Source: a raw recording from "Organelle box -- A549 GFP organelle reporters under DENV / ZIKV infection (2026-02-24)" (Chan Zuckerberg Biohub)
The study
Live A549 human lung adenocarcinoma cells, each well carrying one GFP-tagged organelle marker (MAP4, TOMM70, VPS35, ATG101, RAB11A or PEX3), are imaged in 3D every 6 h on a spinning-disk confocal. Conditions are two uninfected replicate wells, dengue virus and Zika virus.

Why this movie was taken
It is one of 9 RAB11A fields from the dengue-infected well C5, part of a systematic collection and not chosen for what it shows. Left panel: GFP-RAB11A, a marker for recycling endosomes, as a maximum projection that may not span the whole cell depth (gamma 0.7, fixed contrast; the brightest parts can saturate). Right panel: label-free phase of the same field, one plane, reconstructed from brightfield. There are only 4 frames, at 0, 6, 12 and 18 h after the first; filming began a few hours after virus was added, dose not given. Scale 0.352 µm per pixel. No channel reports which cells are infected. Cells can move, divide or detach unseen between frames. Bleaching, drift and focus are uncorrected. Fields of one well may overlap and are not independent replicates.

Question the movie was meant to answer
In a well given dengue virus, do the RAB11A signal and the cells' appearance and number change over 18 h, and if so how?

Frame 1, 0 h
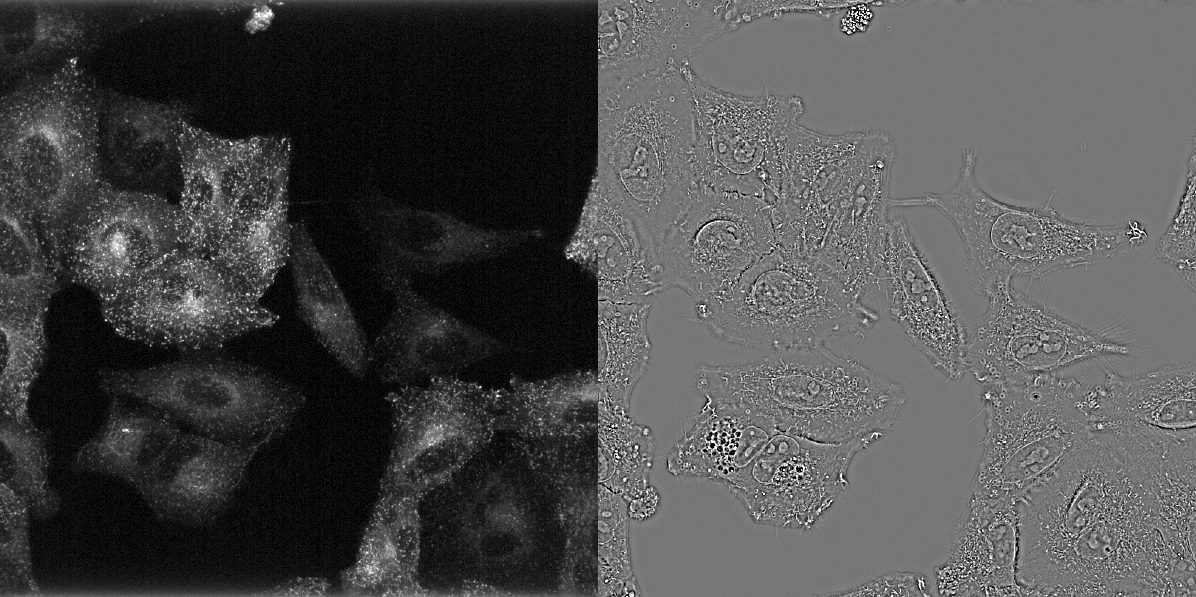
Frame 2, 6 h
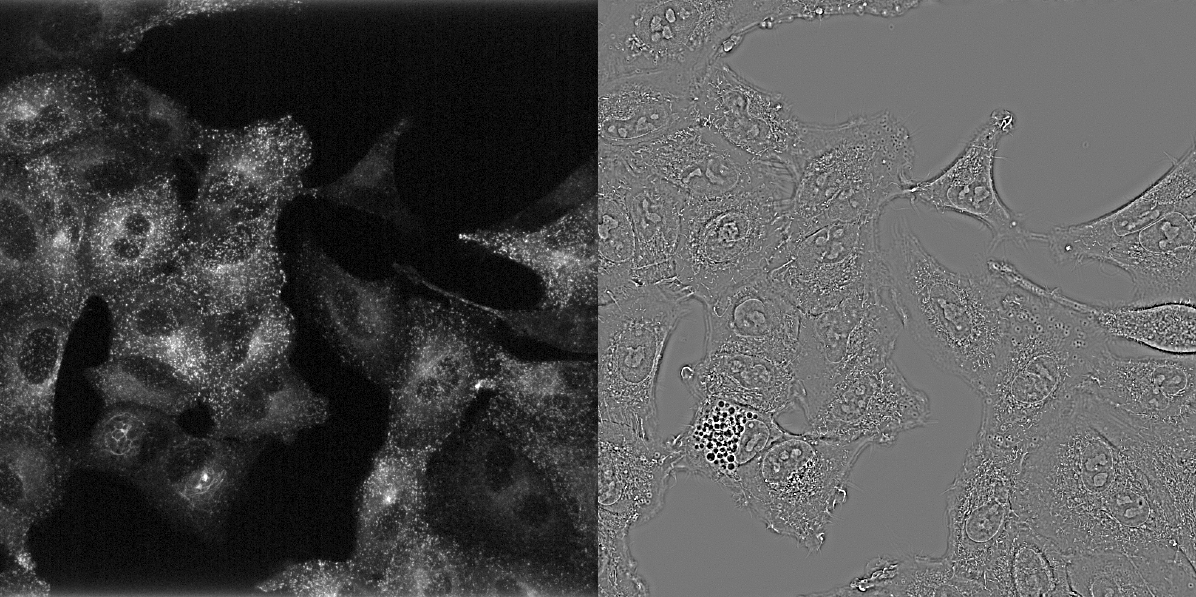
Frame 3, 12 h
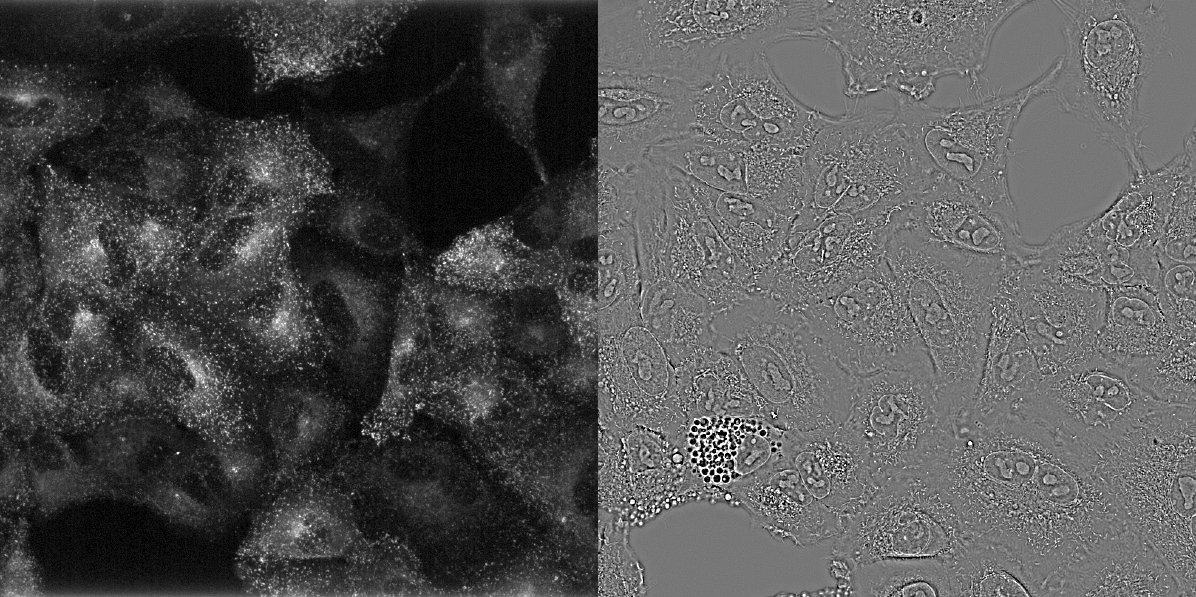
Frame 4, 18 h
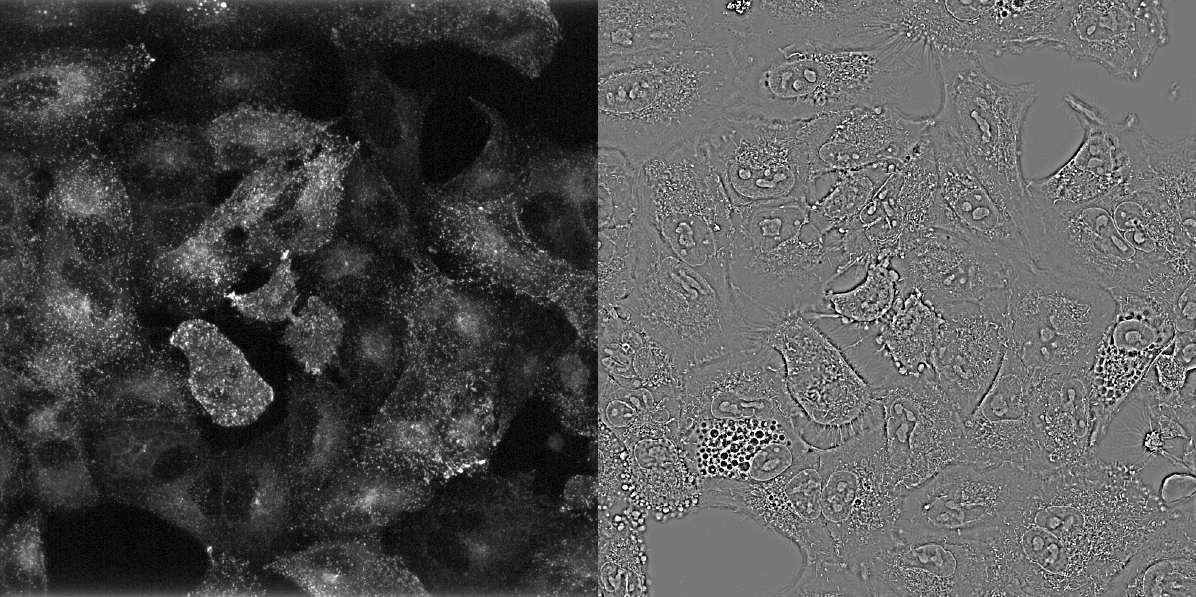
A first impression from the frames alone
RAB11A among long-lived vacuoles goes from faint to bright web to faint while the vacuoles stay. Seen: the vacuoles are present at 0 h, larger and more numerous at 6 h, and still packed at 12 and 18 h. The RAB11A lattice among them peaks only at 6 h, when curved strands appear to converge on a bright node, and is weak afterwards. Known: RAB11A marks recycling membrane, and swollen endosomal vacuoles can change Rab identity as they mature. Inference: the vacuoles may pass through a recycling-competent stage during enlargement and then lose RAB11A. Alternatively, a microtubule-organised recycling compartment was squeezed between vacuoles and later displaced. The converging strands fit the second idea at least as well as true vacuole coats. This is one cell, and the projection may miss membrane.

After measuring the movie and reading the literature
Brief recycling-endosome threads between lasting vacuoles
In one vacuole-filled cell the recycling-endosome marker formed a sharp web of threads at one of four time points and then faded while the vacuoles stayed; no strong complete coat was seen around the resolved vacuoles, and similar threads appeared in a neighbouring cell and in one uninfected cell, neither with a comparable pack of large vacuoles.

The deciding tests cannot be run here: there are no z-slices, no tubulin or centrosome marker and no free-GFP control. What follows is one cell at four times.

Seen: a cell below the central island keeps a pack of phase-dark vacuoles in 4 of 4 frames, while GFP-RAB11A among them forms a sharp web in 1 of 4, at 6 h. Bright ridges cover 10%, 16%, 3% and 3% of the cluster, and median GFP falls 13.3, 10.0, 7.6, 7.6. The arrangement peaks, not the median amount. The 0 h state is already partly threaded and short strands remain at 18 h. Field-wide sharpness and intensity are nearly steady, so global focus or bleaching is not the cause.

The lead proposal, that vacuoles pass through a RAB11A-positive stage, is not supported. Of resolved vacuoles, 0 of 3, 8, 12 and 9 are ringed over three quarters of the edge. Added rings of amplitude 8 were scored closed on 25 of 29 vacuoles at 6-18 h, amplitude 4 on only 1 of 29. Strong complete coats are therefore unlikely at those times; weak or partial ones are not excluded.

Some measurements go the other way. Strands avoid vacuole interiors (28% of strand pixels on vacuoles, which fill 42% of the area), as either squeezing between vacuoles or attachment to their rims would give. Mean rim signal slightly exceeds the signal just outside at 0, 6 and 12 h. Edge cover falls over time along with the web.

The main support for an ordinary cause is that strands occur without packed large vacuoles: in the neighbour at 6 h, with two bright nodes, and in 1 uninfected cell in 1 of 2 uninfected movies. So neither a vacuole pack nor infection is required for strands. Whether they are transient in that uninfected cell is not shown, because cells move through the measured window. The neighbour probably divided between 6 and 12 h, so its strands may have a cell-cycle cause; the vacuolated cell keeps one nucleus.

I favour, at about 65%, a brief tubular state of the recycling compartment bent around the vacuoles. Its microtubule basis is inferred. RAB11A on long recycling tubules is known (nearest paper); what is left as new is one example in a vacuole-packed cell.

Projection: a maximum projection can merge strands at different heights into a false lattice, and a partial one could lose the web at 12 and 18 h; comparison with single-plane phase can misplace strands relative to vacuoles. Six-hour sampling hides the duration. The record has no paper and mentions none of this. Low novelty.

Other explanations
1. Vacuoles gain then lose RAB11A (about 10%). For: GFP rim above interior in 3/3, 8/8, 11/12, 9/9 vacuoles; rim against outside 15.8 v 14.7, 10.8 v 10.6, 7.4 v 7.1 (18 h reversed, 8.8 v 9.1); edge cover falls from 0.39 and 0.29 to 0.04 and 0.06. Against: exclusion of GFP from the interior gives the same rim-interior contrast; no closed rings; strands also occur without large vacuoles. Partial or weak coats remain possible.
2. Web persists outside the projected depth or locally out of focus (about 12%). For: projection may be partial and the z-stack is unavailable. Against: field sharpness unchanged; vacuole imprint on GFP strongest at 12 h, so some GFP at vacuole level is still in view. Untested by z-slices.
3. Cytosolic GFP filling gaps as the whole account (about 3%): could explain the weak mesh at 12-18 h, not the sharp arcs, node or partner strands at 6 h. No free-GFP control.
4. Cell-cycle state as the whole account (about 5%): the partner has two nodes at 6 h and two nuclei stand in its place at 12 h, consistent with unseen division; the left cell shows one nucleus in 4 of 4 frames.
5. Dengue effect: not testable per cell; 1 uninfected cell with strands shows infection is not required for strands, but says nothing about the vacuoles.
The remaining 5% is unassigned.

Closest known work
Nearest: PMC9081326 (passages opened), a review stating that long KIF13A-positive tubules spreading from the perinuclear region carry RAB11A and transferrin. Same: RAB11A on long recycling tubules. Left as new: one example of such threads among a lasting pack of vacuoles, seen at one of four times.
PMC4648529 (passages opened): recycling compartment described as tubular organelles near the nucleus associated with the microtubule organising centre; influenza infection gathers RAB11A there. Differs: influenza, HeLa, no vacuoles or web.
PMC11980590 (passages opened): RAB11 and RAB8 on long tubular membranes over 5 µm, noting conflicting reports on RAB11. No vacuoles.
PMC7948492 (passages opened): tubular recycling endosome biogenesis with Rab10 linking to motors and microtubules.
PMC8325962 (passages opened): recycling tubules growing from macropinosomes, a possible route to vacuole-attached tubules; no RAB11 seen in the passages returned.
PMC11581322 (passages opened): BK polyomavirus causes transient vacuoles, mostly Rab7 and LAMP1 positive. Here the vacuoles last.
PMC7508361 (passages opened): Zika-induced vacuolization in myoblasts; different virus and cell.
PMC5739595 and PMC9124743: abstracts only, not opened.

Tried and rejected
Automatic cluster outline failed at 0 h; hand-set boxes used. A skeleton-length detector ranked puncta chains and cell edges and missed the known web; discarded. An oriented-line detector found the known web (rank 17 of 1047) and the uninfected array (rank 6) but mostly returned cell edges, and ranked the partner's 6 h strands only 208th, so it gives no prevalence and its misses mean little. A search for other dark-vacuole clusters returned rounded, out-of-focus or dead cells and edges, no equal case. My earlier draft said the long arcs cross many vacuoles; the measured strand-on-vacuole fraction (0.28 against 0.42 vacuole area) speaks against that as a general statement, and it is withdrawn.

